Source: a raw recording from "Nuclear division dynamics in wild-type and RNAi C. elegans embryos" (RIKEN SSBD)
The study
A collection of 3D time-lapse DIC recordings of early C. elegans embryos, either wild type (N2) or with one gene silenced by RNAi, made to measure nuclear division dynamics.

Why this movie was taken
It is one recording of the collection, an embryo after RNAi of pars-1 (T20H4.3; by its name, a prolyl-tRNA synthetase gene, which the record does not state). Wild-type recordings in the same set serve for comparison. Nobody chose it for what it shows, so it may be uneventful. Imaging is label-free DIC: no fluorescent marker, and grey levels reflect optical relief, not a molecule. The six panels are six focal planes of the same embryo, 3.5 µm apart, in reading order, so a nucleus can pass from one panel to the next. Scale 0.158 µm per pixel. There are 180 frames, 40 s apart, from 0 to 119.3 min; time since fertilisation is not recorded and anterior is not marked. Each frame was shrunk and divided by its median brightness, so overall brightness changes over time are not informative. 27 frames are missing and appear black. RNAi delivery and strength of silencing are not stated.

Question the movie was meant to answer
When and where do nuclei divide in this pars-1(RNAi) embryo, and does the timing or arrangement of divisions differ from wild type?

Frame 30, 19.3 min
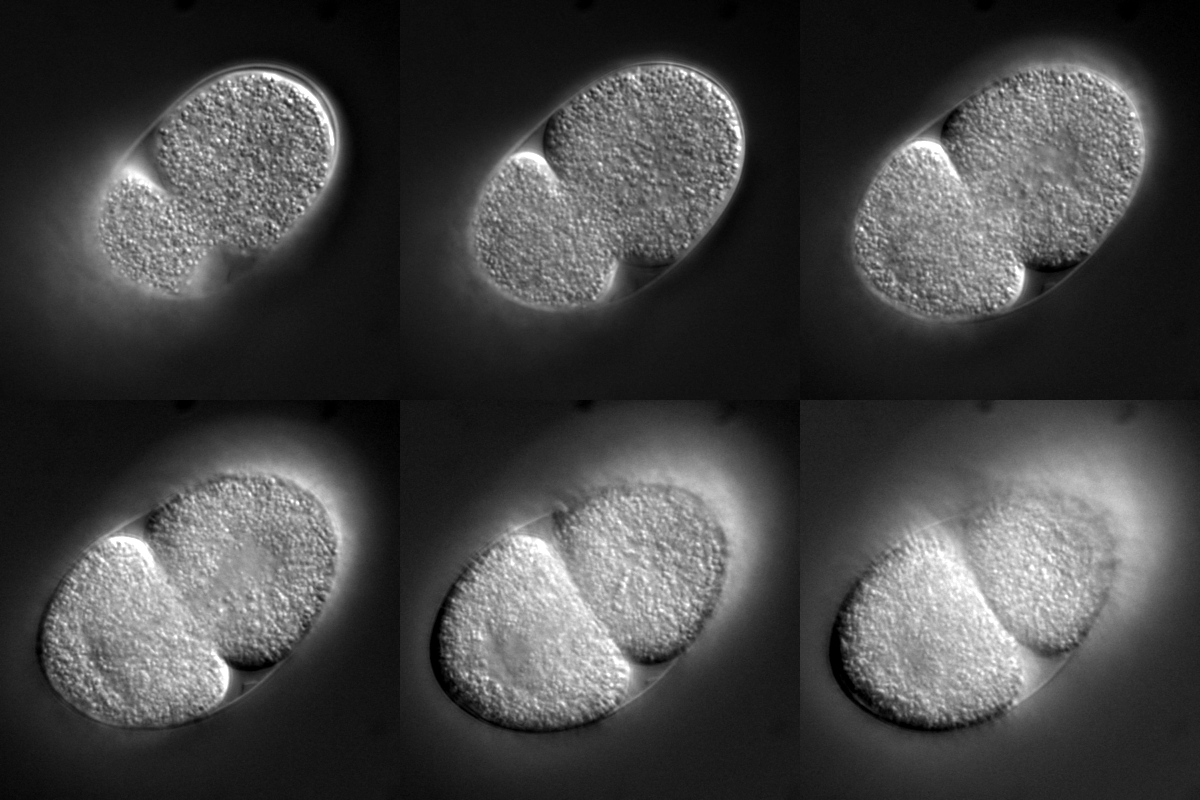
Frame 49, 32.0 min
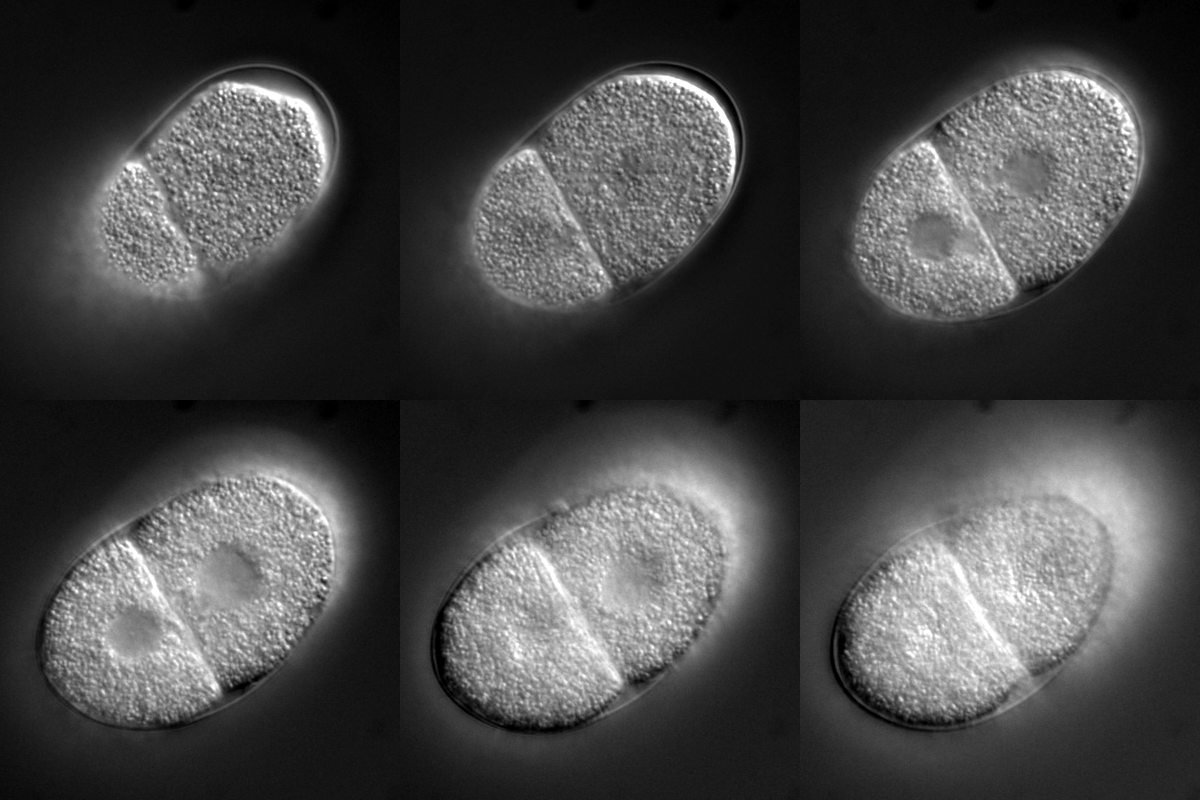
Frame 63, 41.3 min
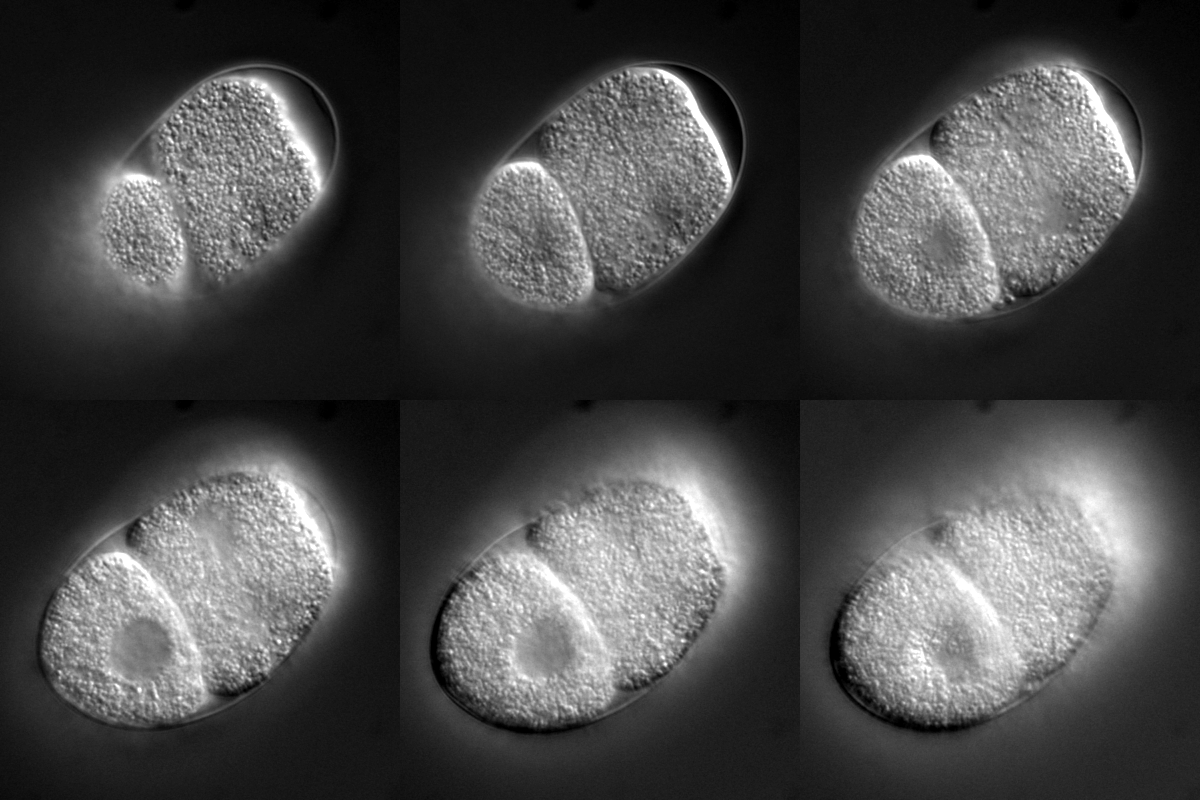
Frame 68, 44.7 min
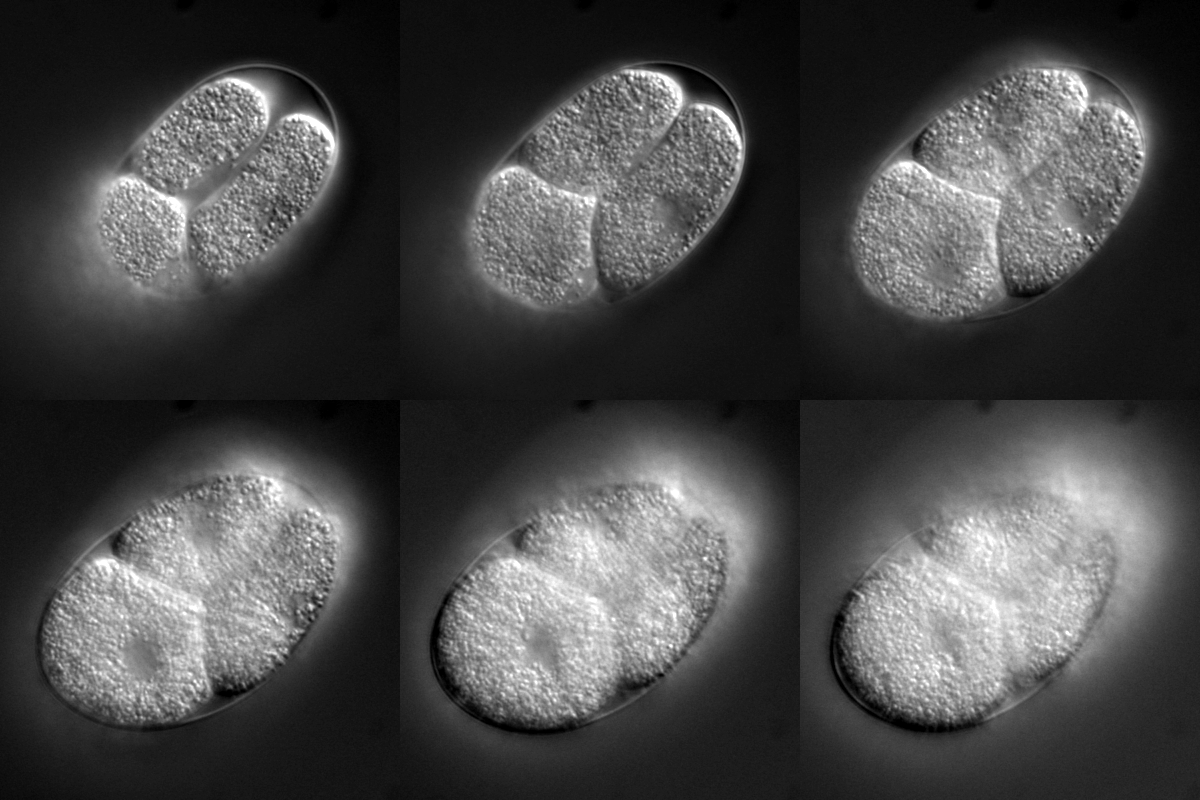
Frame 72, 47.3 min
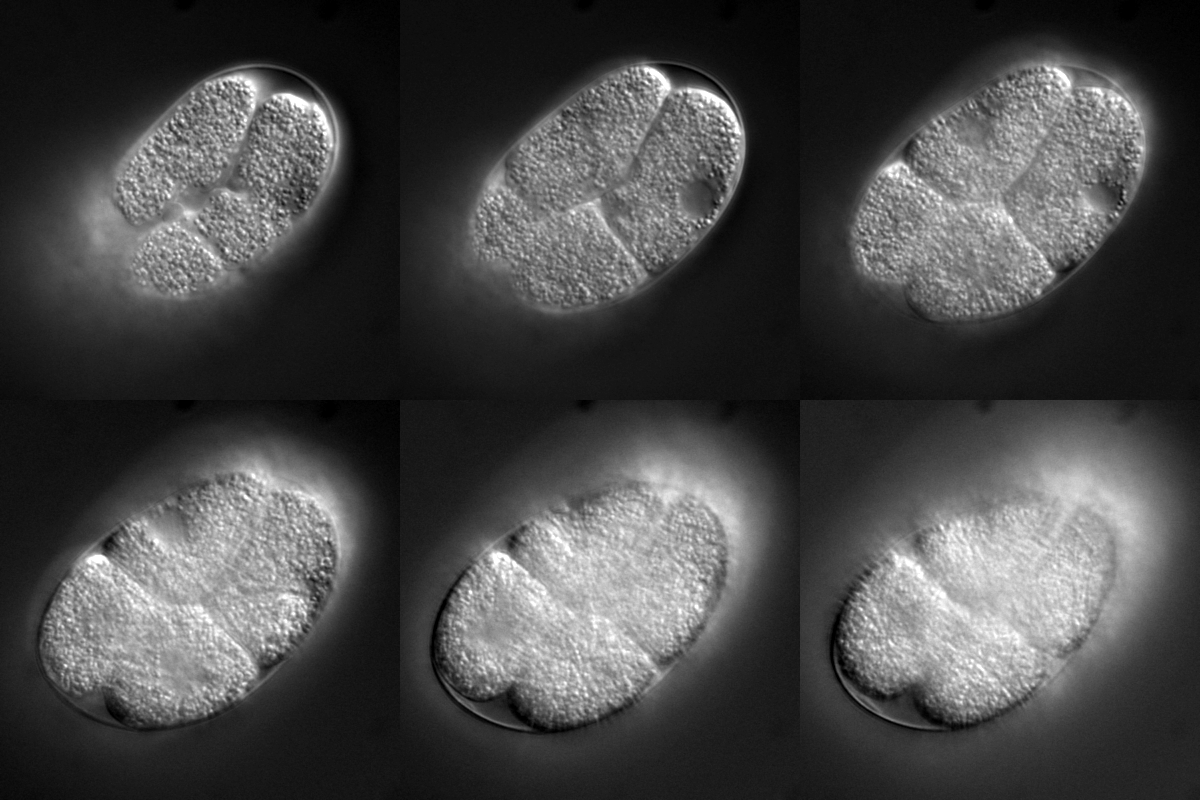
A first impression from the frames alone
Interphase stretches about twofold while mitosis barely lengthens. Seen: first furrow at 18 min, AB furrow at 42, ABa breakdown near 63, and granddaughter breakdowns from about 93. Each breakdown-to-furrow interval still takes only about 4 min. From the notes, wild-type recordings of this set need about 13-15 min per cycle and about 3 min for the mitotic interval. The cycle is therefore stretched about 1.7- to 2.1-fold and mitosis about 1.3-fold. Known: the mitotic fraction of the first cycle is kept constant across temperatures in wild type. Inference: a phase-specific brake on interphase, such as limited translation slowing S phase or build-up of mitotic activators, fits better than a cold session. The basis is one embryo with 40 s sampling.

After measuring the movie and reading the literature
Slow embryo: interphase stretches, and mitosis lengthens too
One early worm embryo treated to silence a protein-synthesis gene divided about 1.8 times more slowly than four untreated ones; its divisions also took somewhat longer, and the recording is too coarse to show whether the time between divisions was slowed more than the divisions themselves.

What cannot be tested comes first. There is one pars-1(RNAi) embryo, no same-day wild type, no recorded temperature and no proof of knock-down. The cause of any slowing is therefore inferred.

The slowing itself is seen. I re-timed the movie and four wild-type movies from full-resolution strips and propagated the reading error. Three of three cycles are longer than in all four wild types: AB 24.3 min against 12.8-14.8, ABa 25.2 against 13.2-14.7, P1 29.7 against 14.7-17.2. Three of three interphases stretch 1.78-1.94-fold.

'Mitosis barely lengthens' is not confirmed. In wild type, breakdown to furrow shortens from about 3 min in the zygote to about 1-2 min in ABa and later cells, so a fixed 3 min is the wrong yardstick. Stage-matched, the mean in the RNAi embryo exceeds all four wild types in four of four cells: 1.30 (P0), 1.32 (AB), 1.40 (P1) and 1.99 (ABa). The single ranges are wide, and three of the four include no change. An AB granddaughter gives 2.20 against two wild types.

Part of the first reader's contrast survives and counts against plain uniform slowing. Pooled, mitosis stretches 1.42-fold [1.18-1.68] and interphase 1.86-fold [1.80-1.92], a difference of 0.44 [0.13-0.73], larger than in four of four wild types in that direction. It is fragile. Without the wild type whose zygote breakdown falls at the movie start, it is 0.33 [-0.02-0.66]. Moving the RNAi breakdown calls by one 40 s frame changes it to 0.07 or 0.81. The first reader's phase-specific brake is thus neither shown nor excluded.

The movie as supplied could produce the contrast but not the slow cycle. Sampling at 40 s, 27 black frames, six planes 3.5 µm apart and shrunken images all blur breakdown by about a frame. No projection or averaging in time is stated, and a 10-min cycle difference is far larger than such errors.

A cold session would slow everything while keeping the zygote's mitotic fraction constant (PMC4415524). The mitotic share here overlaps three of four wild types, so timing alone does not exclude cold. Against it, ABp trails ABa by 5.2 min [3.7-6.7], with 0.0-0.7 in three wild types; names rest on position. The P1 lag is largely explained by scaling.

My best reading, about 50%, is a general slow pace from loss of a translation enzyme. The nearest paper I opened, PMC5058509, times AB and P1 interphase lengthening under replication stress; what remains new is one embryo of another gene with mitosis timed alongside. PARS-1 loss is known to abolish the germline (PMC10995160). Interest is low.

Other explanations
1. Interphase-weighted brake, mitosis lengthened much less (about 25%). For: pooled difference 0.44 [0.13-0.73]; lowest mean mitotic share of 5 embryos; mitosis is insulated from interphase length in human cells (PMC5077699). Against: difference includes zero when WT 030203_02 is dropped, and nearly vanishes (0.07) if the RNAi NEBD calls are one frame early; ABa and granddaughter mitoses about twofold longer. No sub-phase marker, so S phase or mitotic activators are untested.
2. Cold session (about 15%). For: similar stretch of all cycles; mitotic share overlaps 3 of 4 WT; PMC4415524 reports a temperature-independent mitotic fraction in the zygote; file-name dates are over a year apart (2004-09-28 vs early 2003). Against: ABp-ABa lag of 5.2 min [3.7-6.7], where the longest WT limit (1.6 min) scaled 1.86-fold is about 3 min. The P1 lag does not help: scaling largely explains it. Temperature not recorded.
3. Sick or damaged embryo unrelated to pars-1 (about 10%). Not excluded.
4. Artefact. Under 5% for the cycle: frame interval is stated equal and black frames were bracketed. For the mitosis-interphase contrast it is a serious rival, because one frame decides it.

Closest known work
Nearest: PMC5058509 (opened passages). Times interphase from cortical ingression to NEB in AB and P1 after replication stress. Same: same landmarks, interphase lengthens; it also says ABa and ABp divide highly synchronously. Differs: HU or UV, not translation; mitosis not compared in the passages read. What is left as new: the same kind of timing in one pars-1(RNAi) embryo, with mitosis timed beside it, and an ABa-ABp lag.
PMC4415524 (opened passages): first-cycle duration varies with temperature with a constant mitotic fraction within the thermal range. Differs: zygote only, no translation knock-down.
PMC10995160 (opened passages): aminoacyl-tRNA synthetase knock-downs; PARS-1 depletion left no germline. Same gene. Differs: germline; no pars-1 embryo timing in the passages read.
PMC5077699 (opened passages): mitosis insulated from interphase length. Same idea. Differs: human cells.
PMC4309120 (opened passages): cycle duration against cell volume in WT, ptp-2 and ima-3(RNAi). Differs: no mitosis/interphase split in the passages read.
From memory, not checked: large RNAi DIC screens placed translation genes, including tRNA synthetases, in a 'slow pace of development' class.

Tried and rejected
A texture-based nuclear-disc detector did not mark NEBD even in wild type, since spindle and centrosome regions are also granule-poor; no conclusion rests on it. The fixed 3 min WT mitosis was rejected because WT intervals shorten with cell generation. My earlier argument that one WT embryo shows nearly as large a contrast was wrong: WT 030203_02 deviates in the opposite direction (-0.32 against +0.44). My earlier use of the P1 lag against cold was dropped, because scaling largely explains it. AB granddaughters in WT 030214_04 and 030213_02 could not be scored cleanly. Slow nuclear re-formation after the first furrow was seen but its onset is too vague to count. Pronuclear meeting to NEBD was not used because the WT movies start too late. All 10 searches were used; none gave pars-1 early-embryo timing.

